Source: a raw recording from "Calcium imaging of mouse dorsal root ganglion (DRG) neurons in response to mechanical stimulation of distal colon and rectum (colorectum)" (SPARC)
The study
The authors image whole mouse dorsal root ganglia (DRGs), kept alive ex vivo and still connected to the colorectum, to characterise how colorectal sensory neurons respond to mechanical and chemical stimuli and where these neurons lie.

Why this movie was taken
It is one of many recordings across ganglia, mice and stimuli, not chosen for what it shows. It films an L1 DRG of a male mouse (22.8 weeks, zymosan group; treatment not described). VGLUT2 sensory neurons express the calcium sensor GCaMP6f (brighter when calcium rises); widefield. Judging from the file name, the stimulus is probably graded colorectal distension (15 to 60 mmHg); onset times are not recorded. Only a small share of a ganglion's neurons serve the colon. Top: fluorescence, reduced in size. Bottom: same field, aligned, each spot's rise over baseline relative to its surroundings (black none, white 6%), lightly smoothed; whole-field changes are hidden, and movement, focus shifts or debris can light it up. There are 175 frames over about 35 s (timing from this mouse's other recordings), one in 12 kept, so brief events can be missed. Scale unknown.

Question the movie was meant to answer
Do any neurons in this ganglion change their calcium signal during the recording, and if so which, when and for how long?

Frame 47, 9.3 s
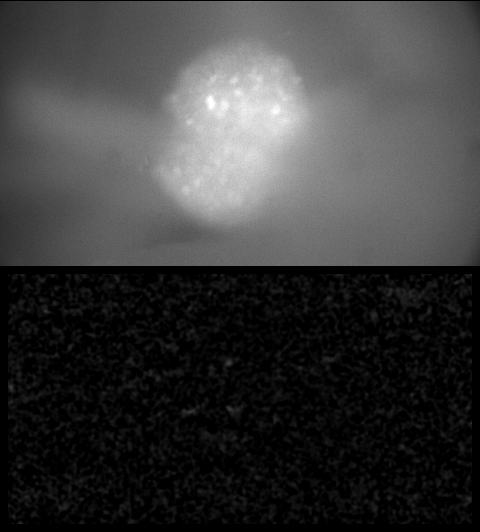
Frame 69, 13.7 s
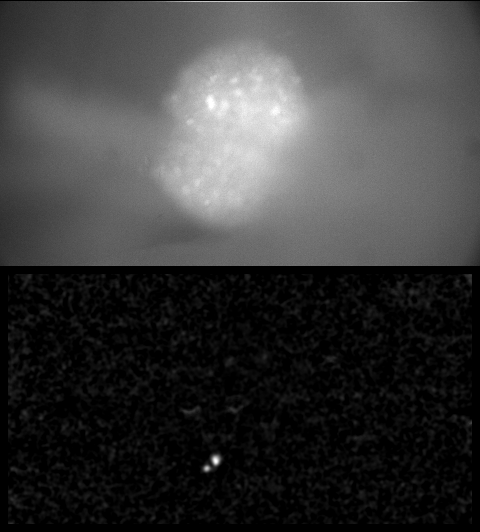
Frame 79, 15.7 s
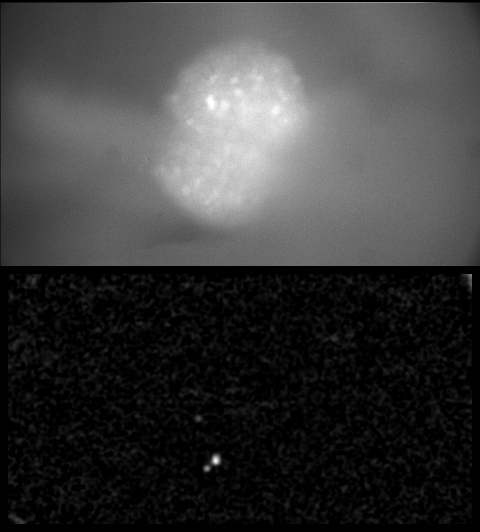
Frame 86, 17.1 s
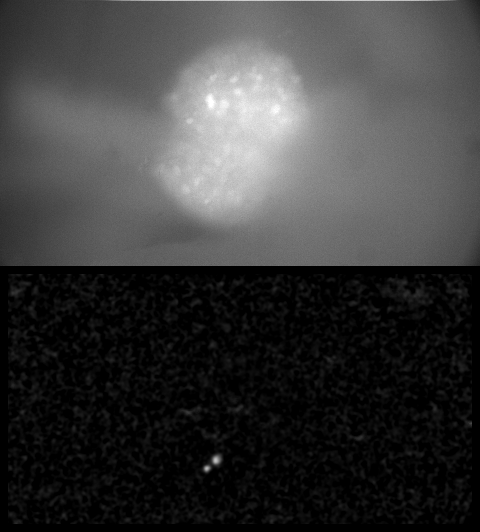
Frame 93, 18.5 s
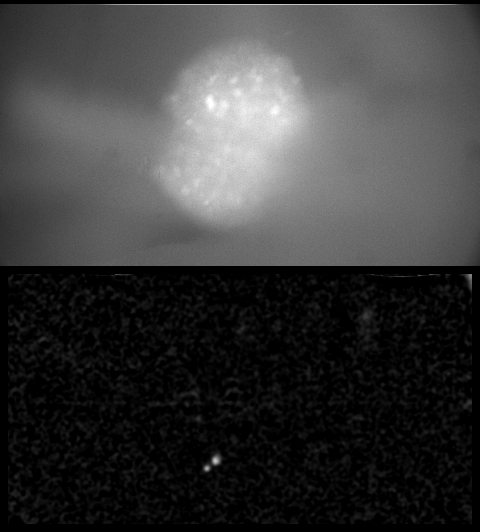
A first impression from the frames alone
The marginal neuron's renewed rises fall near every onset of a roughly 6.5 s step cycle, including two onsets that barely move the tissue. Tissue returns lie at about 10.5, 17, 23.4 and 30 s, and the two large jumps at about 18.4 and 25 s. That gives a cycle of about 6.5 s with a hold of about 5 s. Extrapolating backwards puts two weak, hidden onsets near 5.5 and 12 s. The marginal neuron lifts at about 5.8, 11.9, 17.7-18.5 and 25.5 s, close to all four. Afferents that fire mainly while stretch is changing are known, so this cell may be a low-threshold onset detector. The notes treated these bouts mostly as possibly spontaneous. Against locking are the load already present at 0 s, the extra bout at 15.5-16.5 s, the small lift at 30.0 s, and an upturn at about 17.7 s that slightly precedes the jump. The two early onsets are inferred, not seen as jumps, and four coincidences can arise by chance.

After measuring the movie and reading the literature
Restless sensory neuron brightens slightly at distension steps
Tiny movements of the ganglion reveal four distension steps, and one small, already active nerve cell brightens a little at all four, but one trial of one cell cannot show that the steps cause it or that the cell is an onset detector.

Two tests that the claim needs come first. Repetition of this cell under a logged pressure cannot be tested: no log exists and the soma is not resolved in the other distension movie of this ganglion. General activity during distension was tested and is not significant (p = 0.07-0.13).

What stands firmly is the clock. The first reader guessed two early steps by extrapolation. The deposited file had been motion-corrected, which hid the movement; adding the applied shift back to the residual recovers a staircase with onsets at 5.5, 12.0, 18.4 and 24.9 s and returns about 5 s later. All 3 distension movies opened show four such steps and both flow movies do not. It matches the published 15, 30, 45 and 60 mmHg, 5-s protocol; the pressures themselves are inferred.

One marginal neuron brightens at 4 of 4 onsets, by 1.1, 3.2, 1.6 and 2.3 %, and 0 of 38 static spots match it at any onset with equal apertures. Chance alignment is unlikely (p = 0.018), but leaving out step 2 gives 0.066, each rise alone is ordinary for this cell (83rd-96th percentile), and nothing is corrected for the pattern having been picked after seeing the movie. Step ends show no mean rise.

Against a clean onset detector: 6 of 10 detected rises lie elsewhere, including activity before the first step, a bout 3.5 s into hold 2, and two step ends. It climbs before step 2, responds weakly to abrupt step 3, and its large step-4 transient lags movement by more than half a second. Onset windows still hold 28-37 % of inferred activity in 14 % of the time, largely because of step 4.

Processing could matter. The display is smoothed in time, but these traces come from the unsmoothed top panel. My event detection uses light smoothing that can move starts earlier by about 0.2 s. Keeping one frame in 12 limits timing to about 0.2 s, and the time base is borrowed. File motion correction could create small jumps when tissue moves; controls argue against this but do not rule out a focus change specific to this soma.

Best reading: an ongoing-active neuron with a modest onset bias (about 45 %); chance overlap (about 35 %), cross-talk in the smallest rises (about 15 %) and a true onset detector (about 5 %) remain. Cause, colonic origin and class are untested. If real it is ordinary: splanchnic muscular afferents adapt faster than pelvic ones and splanchnic nerve firing peaks and then falls to a plateau during distension. What is left as new is one cell in one trial. The recovered clock is the useful product.

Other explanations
1. Spontaneous bursts overlapping the steps by chance (about 35 %). For: active at 0 and 2.7 s before any movement; 6 of 10 rises away from onsets; hold bias not significant; random clock phase p = 0.13; leaving out step 2 gives p = 0.066; a cell in Lyr1_2d bursts entirely before the first step. Against: 4 of 4 onsets, p = 0.018; quiet in the same-layer flow movie (but that is one other trial).
2. Motion or focus cross-talk producing the small jumps, on a cell with genuine bursts (about 15 %). For: small jumps fall in the frames where tissue moves, including ends at 10.46 and 29.97 s; controls wander up to 2 % during step 4. Against: 0 of 38 controls match; jump size does not scale with movement (+2.7 % for 0.3 px at 12.07 s; a fall for -4.1 px at 23.5 s).
3. True phasic onset detector as proposed (about 5 %). For: 4 of 4 onsets; onset exceeds rest of hold in 3 of 4 holds. Against: hold 2, pre-stimulus activity, poor match to step abruptness.
Light leak from neighbour B at 10.5-12 s: excluded, nine leak controls -0.5 to +0.3 % against +1.8 %.

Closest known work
Nearest: PMC7991386 (opened, passages): same preparation and same four 5-s steps, LT-muscular class responding to all pressures; differs in not separating onset from hold. PMC6288476 (opened, passages; review): splanchnic muscular afferents adapt faster than pelvic ones and mesenteric ones are often rapidly adapting; the same kind of onset-weighted firing, from nerve recordings rather than calcium. PMC4220011 (opened, passages): splanchnic nerve firing peaks at distension then adapts to a plateau; a whole-nerve recording at 80 mmHg for 60 s. PMC6513768 (opened, passages): same assay in L5-S1; word search found no onset passage. PMC13254814 (opened, passages; bladder preprint): nothing on onset coding found. Left as new: only one cell's possible onset bias on top of ongoing activity, in one trial.

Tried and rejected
Sub-pixel re-registration and Gaussian-amplitude fit (same shape). 38 static controls, first with unequal apertures, then matched at four sizes. Leave-one-step-out, hold-versus-non-hold at three decay constants, circular shifts. Lag scan: best +0.3 s for all steps, -0.6 s for steps 1-3, i.e. before onset. Neighbour leak. Cells B-E: none rises at all four onsets. My first draft called the cell biased toward distension in general; that test is not significant and the claim is dropped. PMC3025511 not available.

